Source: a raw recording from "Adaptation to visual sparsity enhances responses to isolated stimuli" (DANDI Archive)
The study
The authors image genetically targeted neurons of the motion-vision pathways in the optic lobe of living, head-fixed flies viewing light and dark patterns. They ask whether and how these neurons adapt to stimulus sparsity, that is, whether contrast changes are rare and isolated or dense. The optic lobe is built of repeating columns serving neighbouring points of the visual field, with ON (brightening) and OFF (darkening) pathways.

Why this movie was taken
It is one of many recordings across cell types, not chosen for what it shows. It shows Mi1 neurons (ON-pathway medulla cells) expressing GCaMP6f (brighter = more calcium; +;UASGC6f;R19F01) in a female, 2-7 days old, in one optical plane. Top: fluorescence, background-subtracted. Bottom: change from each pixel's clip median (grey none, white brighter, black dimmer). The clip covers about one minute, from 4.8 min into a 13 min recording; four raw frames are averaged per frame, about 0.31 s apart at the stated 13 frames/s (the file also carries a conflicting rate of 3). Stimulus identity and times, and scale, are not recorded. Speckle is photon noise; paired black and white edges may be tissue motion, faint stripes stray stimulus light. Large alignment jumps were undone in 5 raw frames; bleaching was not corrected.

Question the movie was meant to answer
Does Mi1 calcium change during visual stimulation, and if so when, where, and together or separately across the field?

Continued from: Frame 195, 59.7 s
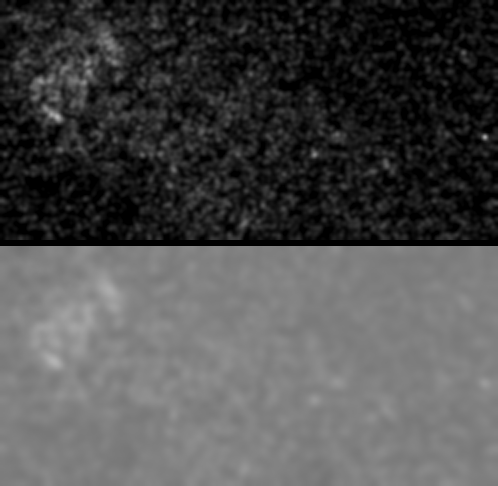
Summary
Mi1 relays brightening to T4 in each medulla column. From other work, light lowers L1's inhibitory glutamate release, Mi1 depolarises and calcium enters (PMC6845231), which GCaMP6f reports with a lag. Here one cluster of beaded Mi1 processes dominates. It starts at nearly three times rest, rises to eight or nine times by 1.5 s and begins to fall after 2.5 s. Its inner beads halve by about 4 s and are near rest by 8.6 s; its outer beads stay raised, recover to about five times rest at 11.1 s, rebound at 15.7 s and reach rest by 18.8 s. Neighbouring processes fall from about three times rest as the cluster rises, and distant ones peak at 2.2-2.5 s. Later responses are brief and patchy: other tissue at 30.5-33.5 s, inner beads and distant tissue at 46.2 s, a distant neurite at 48.9 s and a longer distant phase from 54.5 s. The inner beads rise again at 58.2-58.5 s and 59.7 s without the outer ones. The same beads are resolved throughout, so these changes are mostly calcium; movement is mainly a sideways slip.

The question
Yes, Mi1 calcium changes, at the times above, and largely separately across the field. Within a group, beads rise together over 0.3-0.6 s; between groups, timing differs. The evidence for calcium is that averaged resting frames show the same arbor as the bright ones (pattern correlation about 0.9 after alignment), while tissue without arbors stays flat. In two other Mi1 flies of the dataset, responses spread along the whole labelled layer within one frame and halve in under a second; this fly shows dimmer, less synchronous signals. Stripes do not predict responses. Without stimulus times, neither visual drive nor adaptation can be judged, and the weakest later events are near the noise.

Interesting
The inner and outer beads of one cluster behave independently: the outer ones outlast the inner by over ten seconds early on, and only the inner ones return at 58.5 s. I am confident of the difference, but not whether it means two columns or two layers of Mi1. Single-cell labelling with receptive-field mapping would tell.

The outer beads stay active for about 18 s, although GCaMP6f clears in about a second. Sustained light could do this, as Mi1 holds a plateau during 5 s flashes (PMC6845231), but so could spontaneous depolarisation. Repeating the recording in darkness, with stimulus times logged, would separate them.

The opening peaks come in sequence: neighbouring processes first, then the cluster's inner and mostly its outer beads, then distant tissue. The order does not run steadily in one direction, so I only guess at a moving feature. Edges moved in several directions should reverse the order if the guess is right.

